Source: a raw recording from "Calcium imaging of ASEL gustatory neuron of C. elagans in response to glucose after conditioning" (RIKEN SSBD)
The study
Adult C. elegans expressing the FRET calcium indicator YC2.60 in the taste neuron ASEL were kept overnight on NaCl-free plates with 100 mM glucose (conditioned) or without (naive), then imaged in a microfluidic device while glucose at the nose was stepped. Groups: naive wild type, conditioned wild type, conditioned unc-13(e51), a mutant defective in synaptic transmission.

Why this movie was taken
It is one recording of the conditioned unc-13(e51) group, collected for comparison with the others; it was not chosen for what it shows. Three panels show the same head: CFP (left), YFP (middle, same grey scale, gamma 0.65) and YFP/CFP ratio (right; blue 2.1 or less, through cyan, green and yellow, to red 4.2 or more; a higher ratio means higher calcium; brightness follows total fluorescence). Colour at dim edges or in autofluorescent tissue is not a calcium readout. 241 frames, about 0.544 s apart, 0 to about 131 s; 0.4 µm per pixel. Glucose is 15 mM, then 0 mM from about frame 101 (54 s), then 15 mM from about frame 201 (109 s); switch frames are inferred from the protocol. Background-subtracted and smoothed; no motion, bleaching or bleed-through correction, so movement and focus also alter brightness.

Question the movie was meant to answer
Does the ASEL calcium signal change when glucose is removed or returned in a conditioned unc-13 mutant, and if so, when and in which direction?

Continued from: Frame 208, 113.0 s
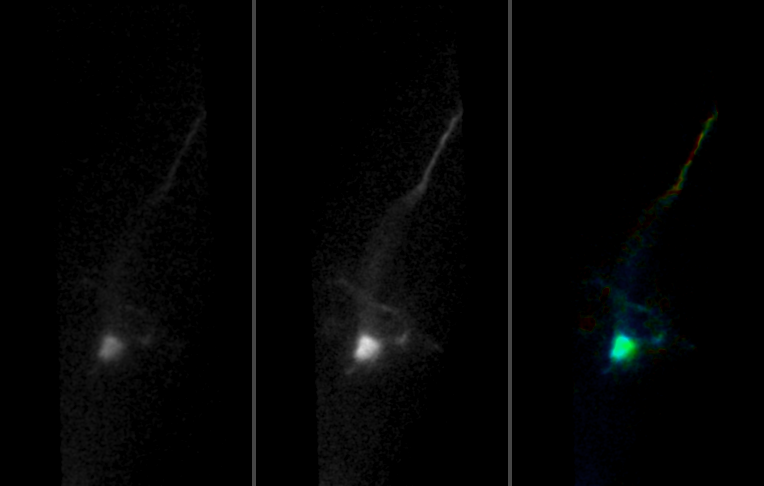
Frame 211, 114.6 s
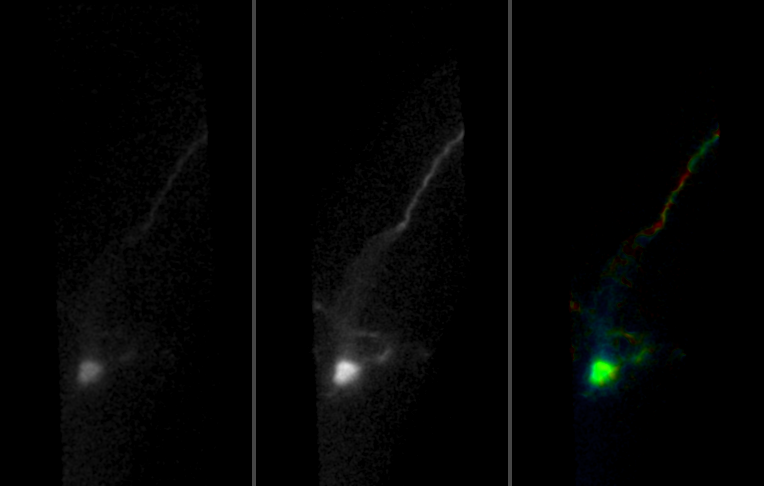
ASEL's calcium sinks a little further and then jumps, roughly 5-6 s after glucose return. The soma's YC2.60 ratio stays just under a third of the scale at 113.5 and about a third at 114.1 s, the lowest since the rise after removal, then rises to about mid-scale in the single frame to 114.6 s. CFP dims while YFP stays bright, and the axon bend rises too, so FRET has probably increased. The size is less secure because the head pulls back and the soma moves away from the nose during this step; the higher patch on its axon-bend side is probably misalignment.

Voltage-gated channels have probably reopened together on a new depolarisation. Glucose return has therefore not silenced ASEL, and this second rebound weakens my suggestion of reduced drive. Whether it climbs to the upper quarter, as swings without glucose did, remains to be seen.

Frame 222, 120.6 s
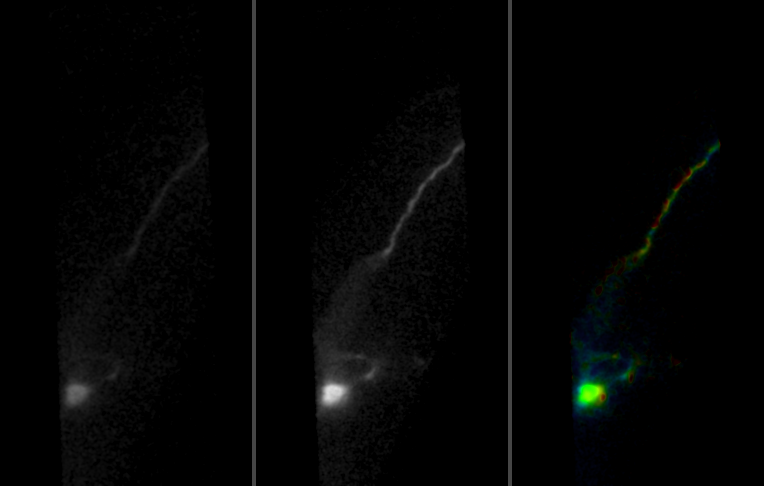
ASEL's calcium keeps fluctuating around mid-scale after glucose return, without regaining the high levels seen in its absence. The jump at 114.6 s continues to roughly 60% of the scale in the soma's YC2.60 ratio at 115.2-115.7 s, but falls to just under mid-scale by 116.8 s and hovers near there through 118.4 s. The ratio edges up to about mid-scale at 119.5 s, with the soma almost still, slips again, and reaches about 57% at 120.6 s. That last step is less secure because the soma moves away from the nose by about its own width or more; the high patch on its axon-bend side is probably misalignment.

Voltage-gated channels probably still open intermittently, but too briefly or too few at a time to outpace extrusion for long. The rebound stopped short of the upper quarter, which partly restores the case for reduced drive after glucose return. However, ASEL swung higher than this at constant glucose before removal, so a spontaneous lull remains possible, and calcium has not returned to its earlier troughs.

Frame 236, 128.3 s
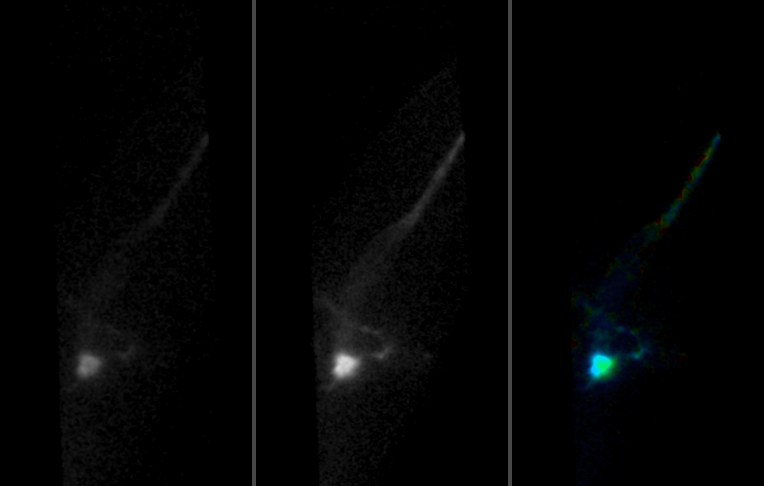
ASEL completes another full calcium swing with glucose back at 15 mM. The soma's YC2.60 ratio briefly reaches the upper quarter of the scale at 121.7 s as CFP dims and the axon bend rises too, so my earlier point that high levels were not regained after glucose return no longer holds. The hot patches facing the bend are probably misalignment, and the soma touches the edge of the imaged field here, but the bend lies clear of that edge and supports the rise.

The ratio then eases to just above mid-scale by 124-125 s, with the soma almost still, and falls further to about 45% at 127.2 s and roughly a quarter by 128.3 s. CFP brightens while YFP changes little, and the bend falls too, indicating lost FRET. The soma moves toward the nose and the dendrite blurs, so the final level is less certain.

Channels probably reopened together, then closed, leaving extrusion to win. This is the lowest level since the rise after removal, which fits reduced drive with glucose present. However, its late arrival, about 19 s after return, and the intervening swing make a direct OFF response hard to claim; spontaneous activity remains sufficient.

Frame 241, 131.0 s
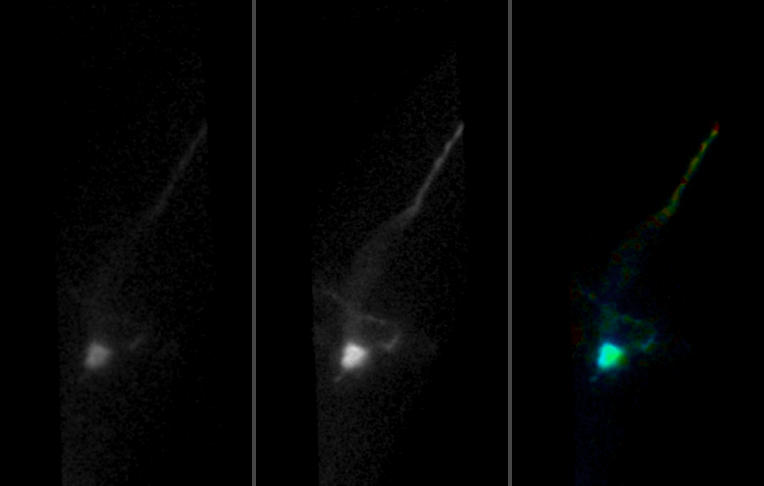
ASEL's calcium bottoms out and starts rising again as the recording ends, with glucose back at 15 mM. The soma's YC2.60 ratio falls from about a quarter of the scale to the lower fifth at 129.4 s, the lowest since the rise after removal and close to the troughs near 39, 44 and 54 s. The soma is in nearly the same place as at 128.3 s, so that fall is probably real. The ratio then climbs to about 30% by 131.0 s as CFP dims slightly and YFP changes little. Channels have probably begun reopening, though movement toward the nose makes the size of the rise less certain.

Overall, this conditioned unc-13 neuron held its highest, most sustained calcium without glucose and went lower after glucose returned. That fits OFF-type drive that does not need UNC-13-dependent transmission. Large swings at constant glucose mean this recording alone cannot separate it from spontaneous activity, but its rise starts at the same moment as in most other recordings compared, which favours a real response. Averaging all animals aligned to the switches would test it.

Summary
ASEL carries taste signals from a ciliated dendrite at the nose to its axon in the nerve ring. Its calcium level reflects channel-mediated entry balanced against extrusion. Here the soma's YC2.60 ratio never settled. With 15 mM glucose it sank almost to the bottom of the scale at 4.4-4.9 s, jumped to about 60% by 6.5 s, and stayed mostly high until about 26 s, with a dip to mid-scale near 17 s. Troughs near 32, 39 and 44 s were separated by short rises, and a steep swing passed 80% at 47-48 s. It was down to about 15% at 54.0 s, then rose between 54.6 and 55.1 s, as glucose was due to be removed, and stayed mostly high until about 107 s. Dips near 65, 87 and 98 s reached only about 60%, then just under mid-scale. From 107.5 s it fell to about 35% by 110.8 s, around glucose return, rebounded several times, briefly to the upper quarter at 121.7 s, and reached the lower fifth at 129.4 s before rising again. CFP and YFP often changed in opposite ways, so the main swings are real FRET changes. Voltage-gated channels probably drove them; in other work ASEL fires all-or-none depolarisations that need the L-type channel EGL-19 (PMC6401061). Voltage was not measured here.

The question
ASEL's calcium changed around both switches: up from within about a frame of removal, then down around return. Calcium averaged about 75% of the scale without glucose, against 49% before and 46% after, and stayed above about 45% for some 53 s, against about 21 s for the longest earlier stretch. This fits an OFF-type response that does not need UNC-13-dependent transmission. On its own this trace is not proof: rises at 5-6.5 and 44-46 s were as steep without a switch, the final fall began about 1 s before the inferred return, and calcium swung high again at 121.7 s. Other recordings help. Of five compared, four (two conditioned unc-13, one naive and one conditioned wild type) also rose within a frame or so of 54.6 s and ended low after glucose return; one conditioned unc-13 animal instead fell first and rose several seconds later. A shared onset makes removal the likelier cause here. One or a few animals per group cannot show what conditioning or the mutation changed.

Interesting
1. ASEL made large calcium swings at constant glucose (5-48 s) despite the unc-13 mutation. They could be intrinsic, or driven by peptides, gap junctions, flow or excitation light. Two other unc-13 recordings were nearly quiet before removal, while a conditioned wild type also fluctuated, so the mutation alone does not explain them. I am confident of the swings, not their source. Test: record without switches at varied light and flow, then in unc-13 animals also lacking UNC-31 or innexins, or with ASEL-specific calcium-channel loss.

2. Without glucose, faster dips rode on a raised calcium floor (57-107 s). Glucose may set ASEL's excitability rather than trigger one transient. Steady drift in the ratio is unlikely to explain this, because the 129.4 s trough returns close to the pre-removal ones. Confidence is moderate for the pattern, lower for the cause. Test: repeat and randomise the timing of removal, with osmotically matched and sham switches.

3. The ring process bends into the spot beside the soma, and the spot's ratio follows the soma's through most of the recording (for example the trough at 38.8 s and the peak at 121.7 s). Calcium changes may reach ASEL's axon and peptide release sites. Identity is fairly likely; coupling is uncertain because the bend is dim and soma light may spread. Test: confocal imaging with axon-targeted indicators and a cell-specific membrane marker.

